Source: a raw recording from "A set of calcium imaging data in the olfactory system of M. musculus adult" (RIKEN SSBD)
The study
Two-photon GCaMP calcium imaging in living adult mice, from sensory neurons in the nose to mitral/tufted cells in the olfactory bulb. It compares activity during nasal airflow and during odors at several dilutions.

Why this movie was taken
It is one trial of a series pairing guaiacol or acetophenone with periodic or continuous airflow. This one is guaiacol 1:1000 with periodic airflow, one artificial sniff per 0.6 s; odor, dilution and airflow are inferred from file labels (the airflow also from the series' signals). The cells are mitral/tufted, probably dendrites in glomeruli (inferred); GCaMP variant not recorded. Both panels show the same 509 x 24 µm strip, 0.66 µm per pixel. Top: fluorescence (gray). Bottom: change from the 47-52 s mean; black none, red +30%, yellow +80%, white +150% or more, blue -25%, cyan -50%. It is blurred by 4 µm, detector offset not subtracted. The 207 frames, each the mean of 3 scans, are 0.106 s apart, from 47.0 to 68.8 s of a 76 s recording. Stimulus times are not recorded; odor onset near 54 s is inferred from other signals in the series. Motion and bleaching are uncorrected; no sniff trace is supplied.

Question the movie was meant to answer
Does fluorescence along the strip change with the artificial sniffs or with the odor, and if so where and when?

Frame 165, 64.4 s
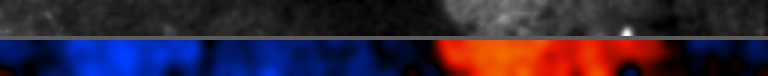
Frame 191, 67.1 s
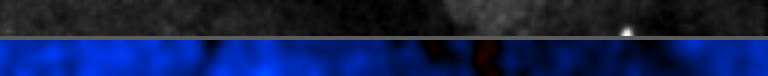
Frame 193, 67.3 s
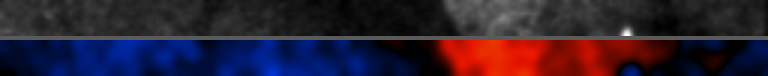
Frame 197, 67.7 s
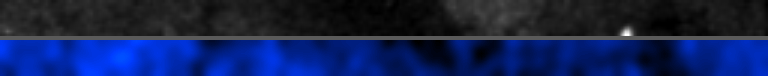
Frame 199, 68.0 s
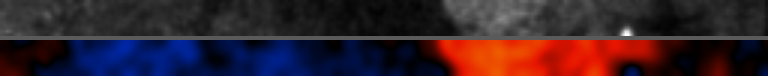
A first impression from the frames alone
Airflow responses reverse rank after guaiacol: weakly odor-driven tissue exceeds its own pre-odor crests while the strongest responders lose most of theirs. Seen: before odor the crests beyond the border are modest. From about 62 s they reach about +40 to +60%, with troughs near or about 10% below the mean, and show no obvious decline by 68.6 s. The first stretch, driven to about +150% by odor, barely swings at first and only partly recovers. Known: receptor adaptation can weaken later sensory drive, and interglomerular inhibition can reshape mitral/tufted output. Inference: adaptation explains the weak stretch but not neighbours rising above their pre-odor level. Those may reflect rebound, disinhibition or potentiated airflow drive. According to the notes, released inhibition from the first stretch alone fits poorly, because acetophenone produces similar growth without depressing that stretch.

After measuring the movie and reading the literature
Airflow responses grow in one region after odor
In all four trials examined with pulsed air, one patch of a mouse's smell center responded 1.7 to 2 times as strongly to odorless air puffs after a six-second odor as before, while regions to its left responded less; the cause is untested.

What is missing comes first. No odor-free trial, nasal-pressure trace, odor-concentration trace, sensory-terminal recording or second mouse was available. The change after odor is seen; that odor causes it, and how, is not tested.

Mitral and tufted cells respond to air moving through the nose as well as to odor. Here every region of the strip pulses about every 0.6 s before odor. Guaiacol then drives the left and middle regions hard for six seconds. When it ends, the strip splits. In the first stretch the pulses nearly vanish and recover slowly, from 0.015 to 0.039 against 0.062 before. Beyond the dim border, after a depression of roughly a second, they return larger: 0.105±0.008 before, 0.178±0.009 after.

The growth appears in 4 of 4 periodic-airflow trials, two with guaiacol and two with acetophenone. In each, 10 of 10 counted crests exceed every pre-odor crest and 13 of 13 bins between 300 and 430 µm grow, by 1.7- to 2.0-fold for the main region; outside, at most a border bin does. The loss in the first stretch to about half is specific to the two guaiacol trials; acetophenone leaves it at 0.85.

Two of the reader's words fail. The rank was not reversed: the growing region already had the largest airflow swing, and the gap widened from 1.7- to 6.6-fold. Nor was it simply 'weakly odor-driven'.

Averaging three scans per frame cannot produce the change: alternate frames give the same ratios. Focus drift exists, but in trial 108 the bright spot is stable while the response doubles. A stronger air pulse alone should not leave the far-right region unchanged and the left weaker.

Under continuous airflow the region is depressed, then ends only 8-11% above its earlier mean. This suggests a change in the response to pulses, but only two trials exist and the bright spot dims, by almost half in 110, so that control is weak.

Evidence divides on cause. Release from left-hand inhibition fits guaiacol (-0.54, -0.63) but not acetophenone (+0.64, +0.53). Residual odor is the strongest rival: the odor-like timing does not persist, though guaiacol trials do not return exactly to pre-odor timing. Priming by depression, disinhibition from elsewhere, or reset of an adapted airflow response remain inference. Weakened regions fit habituation through reduced sensory input.

The record has no paper text, and the likely source, Iwata et al. 2017, could not be read. The nearest opened result is that some mitral/tufted cells respond to falling odor concentration. What is left as possibly new is the lasting, glomerulus-scale growth of responses to odorless air. Blank-odor trials and pressure and odor traces would decide.

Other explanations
1. Stronger nasal pressure pulse after odor; no trace, so not directly tested. Against a simple version: R6 is 1.03, 0.88, 0.85, 0.98 and R0-R3 fall in 4 of 4. A pressure change plus adaptation elsewhere is not excluded. About 8%.
2. Focus or lateral drift. For: the bright spot dims 8% (111) and 16% (112), and R4 texture correlation falls to 0.92 and 0.88. Against: in 108 the spot is stable (0.644 to 0.651) while growth is about 2-fold; in 107 it dims only 3% with 2-fold growth. About 3% as main cause.
3. Residual low-concentration odor; no concentration trace. For: non-monotonic M/T concentration responses (PMC11908152, abstract only). Against: growth is sustained or rising, and no comparable elevation appears in steady flow (imperfect control). R4 leads R6 by 21-25 degrees before, 46-88 during odor, and between 29 degrees lead and 3 degrees lag afterwards, so the odor timing does not persist. With guaiacol the lead falls below its pre-odor value, so timing is not exactly restored. About 18%.
4. Release of lateral inhibition from R0-R3. For: with guaiacol, R4 swing anticorrelates with their summed swing (-0.54, -0.63), though only 10 cycles each with slow trends. Against: +0.64 and +0.53 with acetophenone, where growth is larger although R0-R3 lose less. About 20% as contributor; glomeruli outside the strip untested.
5. Indicator nonlinearity. A higher operating level may exaggerate the gain (mean also rises 1.4-1.8-fold), but large swings start from a depressed baseline. About 5% as main cause.

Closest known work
Nearest opened: PMC6397952 (Odor Concentration Change Coding; passages read): a subset of mouse M/T cells prefers concentration decrements or increments across sniffs. Same: extra sniff-linked output when odor falls. Left as new: a glomerulus-scale increase in the response to odorless airflow pulses lasting at least 6-7 s after two odors, beside weakened neighbors.
PMC4585128 (glomerular habituation; passages opened): M/T glomerular GCaMP odor responses fall for minutes after 30 s odor, attributed to reduced sensory input. Same: fits the weakened R1-R3. Differs: tests odor responses after longer exposure; no enhancement in the passages read.
PMC7378796 (respiration-locking; passages opened): sniff-locked sensory and M/T GCaMP signals; no post-odor change in airflow response in the passages read.
PMC13116878 (basal activity map; passages opened): glomerulus-specific airflow-driven basal activity; slow ratio sensor, prolonged odor, no per-sniff gain.
PMC4672005 and PMC7335155, passages opened: no post-odor airflow enhancement in the passages read.
PMC11908152 (abstract only): non-monotonic M/T glomeruli, relevant to residual odor.
Patterson et al. 2013, 'odor afterimage', is a lead from memory; searches did not return it.

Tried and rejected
Focus shift: spot stable in 108 despite 2-fold growth; modest drift in 111 and 112, marked in 110. Simple global pressure increase: R6 unchanged or lower and R0-R3 lower in 4 of 4. Frame averaging or sampling: each frame is the mean of 3 scans and about 5.7 frames span a sniff; using alternate frames gives 1.67/1.70, 1.83/1.81, 1.94/2.04, 2.05/2.04. This blunts peaks equally before and after, so it cannot create the growth. Excerpting: no part before 47.0 or after 68.8 s could be checked. Offset: not subtracted, so percentages are understated; swing ratios are offset-independent. Display: gray and color agree in R4 (r 0.998); color inversion fails in saturated R1, so gray was used. Carry-over: none measurable from 111 to 112, but pre-odor R4 is higher in 111/112 than 107/108, so slower drift exists. Absolute phases depend on the fitted period, so phases relative to R6 are used. Corrected after re-checking: the first draft gave a build-up to 65 s for both odors; it applies to acetophenone only.

